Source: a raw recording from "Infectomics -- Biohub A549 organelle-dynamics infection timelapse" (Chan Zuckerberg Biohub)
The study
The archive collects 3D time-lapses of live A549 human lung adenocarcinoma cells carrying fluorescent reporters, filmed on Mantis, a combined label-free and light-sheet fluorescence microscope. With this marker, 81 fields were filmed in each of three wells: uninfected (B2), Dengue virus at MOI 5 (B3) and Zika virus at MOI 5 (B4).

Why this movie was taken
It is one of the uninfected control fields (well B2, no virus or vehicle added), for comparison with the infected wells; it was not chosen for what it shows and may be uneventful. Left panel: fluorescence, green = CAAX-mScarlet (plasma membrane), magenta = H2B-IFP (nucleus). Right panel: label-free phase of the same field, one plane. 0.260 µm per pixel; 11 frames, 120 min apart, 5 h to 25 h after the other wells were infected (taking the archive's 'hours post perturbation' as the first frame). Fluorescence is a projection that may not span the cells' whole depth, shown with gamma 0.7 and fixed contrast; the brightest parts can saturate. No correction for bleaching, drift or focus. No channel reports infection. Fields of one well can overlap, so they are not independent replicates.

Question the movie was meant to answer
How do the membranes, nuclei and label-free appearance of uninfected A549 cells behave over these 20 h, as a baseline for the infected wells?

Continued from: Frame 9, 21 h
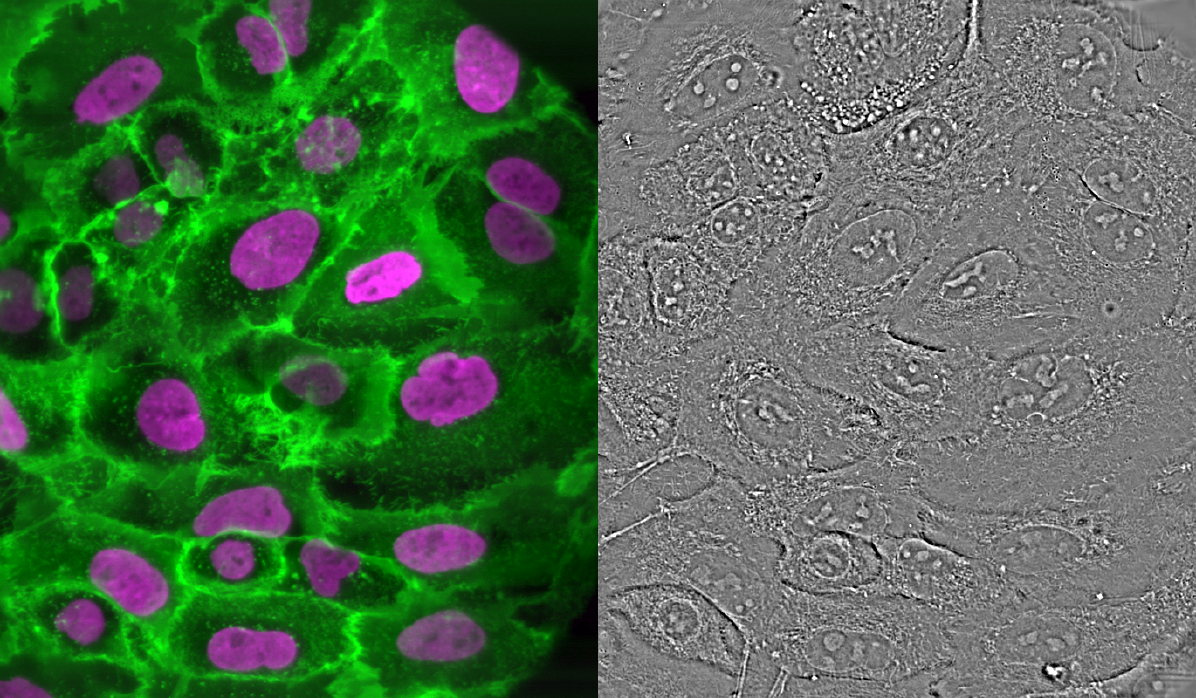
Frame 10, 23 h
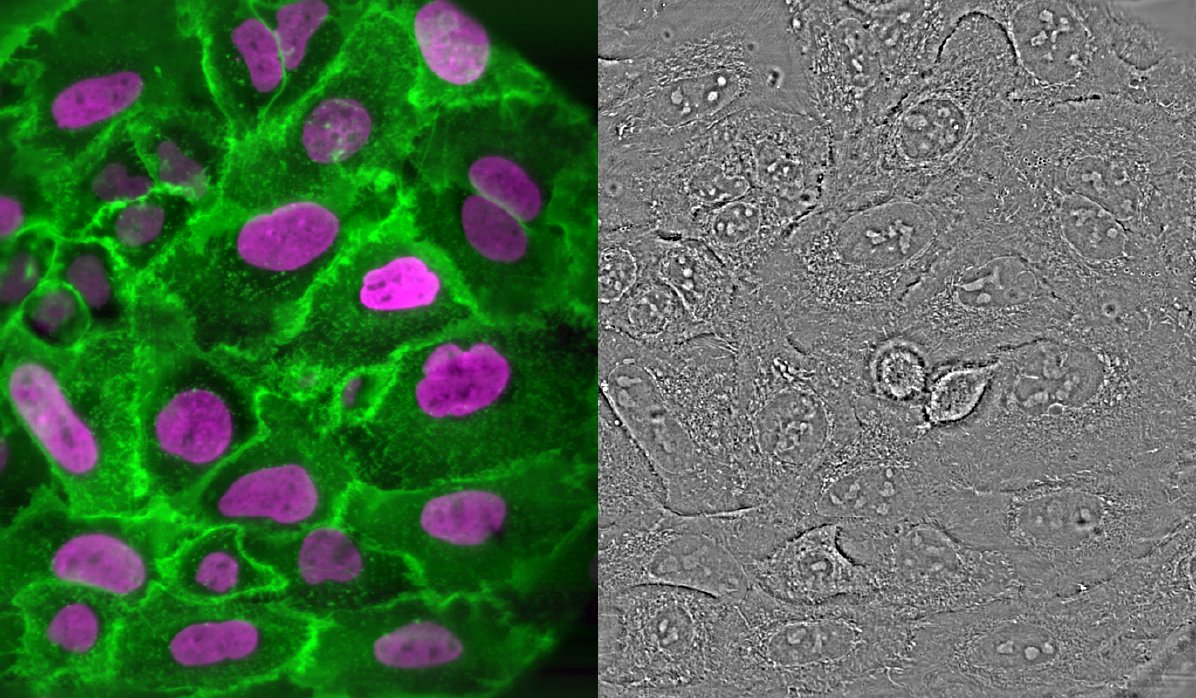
The dim-nucleus cell has probably divided, the clearest change here. Where its single large nucleus lay, two compact, phase-bright cells sit with centres about 17 µm apart. H2B shows only two small, faint clumps, about 12 µm apart and covering 30 µm² or less each, against about 170 µm² at 21 h. Such small bodies fit chromatin still compact at the end of mitosis, dimmed by low expression and perhaps by tall cells partly outside the projection. Detaching or dying cells are not fully excluded, but matched pairing with no obvious fragmentation favours division.

The left-hand pair has also changed: one partner's nucleus has been replaced by two of about half its area and the same brightness, roughly 12 µm apart, one inside a rounded membrane outline. Division of that partner is likelier than a newcomer. The upper-margin pair still shares its seam, and phase now resolves nucleoli where the granular texture was, fitting re-spreading daughters.

Nuclear shape again tracks local load. The large nucleus above the small lower cell lost its concavity as that cell shifted and became pointed; the bean and three-cornered nuclei rounded. The exceptionally bright nucleus became notched again, while the multilobed one stays cleft.

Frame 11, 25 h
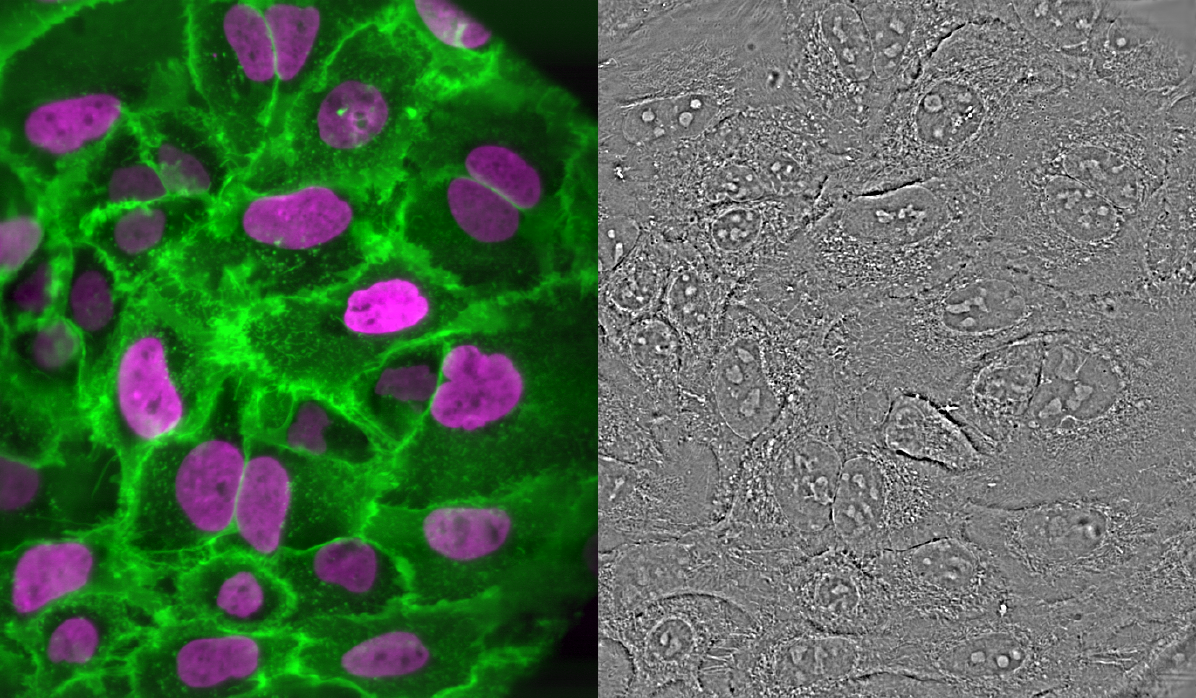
The rounded pair has re-spread as two living daughters, so division of the dim-nucleus cell is now well supported over detachment or death. Their nuclei have moved from about 12 to 28 µm apart and enlarged to roughly 100 µm², with similarly weak H2B-IFP, as expected if both inherited low expression. Phase resolves nucleoli in the daughter now pressed against the multilobed nucleus; its sister is flatter but still angular and phase-dense.

Migration is also packing the sheet. The elongated-nucleus cell at the left has crawled inward about 26 µm, its nucleus bending into a bean. The round-nucleus cell moved about 16 µm to meet its lower neighbour across a thin seam; both nuclei were visible earlier, so this is contact, not division. Dense CAAX-mScarlet where several margins converge probably marks overlapping protrusions.

At the left edge, the rounded membrane outline has opened and the two small nuclei have separated slightly, to about 15 µm, fitting re-spreading daughters. The multilobed nucleus remains cleft. By 25 h, uninfected cells still move, deform and divide without clear new death.

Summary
These A549 cells form a flat sheet in which migration, reversible adhesion and division continually rearrange neighbours. CAAX-mScarlet shows margins spreading, retracting and leaving probable retraction fibres. From 5 h onward, some cells crawled roughly 10-36 µm between frames, swapped neighbours and closed gaps. At 15 h the dim-nucleus cell pulled back, then refilled its space by 17 h. Many nuclei changed shape as their cells moved: one bent into a horseshoe at 11 h and relaxed by 13 h, probably under cytoskeletal load.

Division ran through the whole movie. An edge nucleus looked prophase-like at 11 h and was replaced by two by 13 h; at 15 h a pair at the lower edge still held condensed H2B bars, as in telophase. An upper-left cell rounded with condensed H2B at 19 h, and by 21 h two re-spread daughters had nucleoli again. The dim-nucleus cell and one partner of the left-hand pair probably divided before 23 h; by 25 h their daughters were spreading. Divisions at the lower left (15 h) and upper margin (21 h) are less certain because mitosis fell between frames. At 25 h the sheet remained continuous and mostly in interphase.

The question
Partly. As a qualitative baseline, uninfected cells show mobile, fringed membranes, mostly decondensed but often lobed or dented nuclei, and phase views with distinct nucleoli and granular cytoplasm (5, 11, 15, 21 and 25 h). Rounding and phase brightness occur here without infection and can be reversible: see the pair at 5 h, the telophase pair at 15 h, the mitotic cell at 19 h with its daughters at 21 h, and the pair at 23 h re-spread at 25 h. I saw no clear new death, but the rounded cell at 9 h is unresolved and debris was present at 5 h. One field sampled every two hours cannot give division or death rates. Displayed H2B brightness falls by about 40%, and by 40-50% in two other uninfected fields, so dimming alone must not be read as a cell response. This movie shows no viral effect without the infected wells.

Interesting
1. The multilobed nucleus kept its clefts through 25 h while others reshaped reversibly. This could reflect a lamina defect or abnormal ploidy after a faulty division. Persistence: fairly sure; cause: speculative. Test with lamin A/C and B1 staining, DNA content measurement and lamin rescue.

2. Some nuclei sit pressed across a membrane seam for many hours (the left-hand pair, 5 to 21 h, until one partner probably divided), while others meet and part within one or two frames. Lasting pairs may be sisters or strongly adherent neighbours. Pattern: moderately sure; cause: unknown. Test with lineage tracking at 5-10 min intervals and E-cadherin perturbation.

3. A membrane arc or ring surrounded a nucleus in the upper-left pair from 7 to 17 h, before the other partner rounded for mitosis at 19 h. Overlap is likelier than partial cell-in-cell entry, but I am unsure. Test with full z-stacks, two-colour mosaic membranes and ROCK inhibition, since Rho/ROCK signalling drives entosis in other cancer cells (PMC12524069).

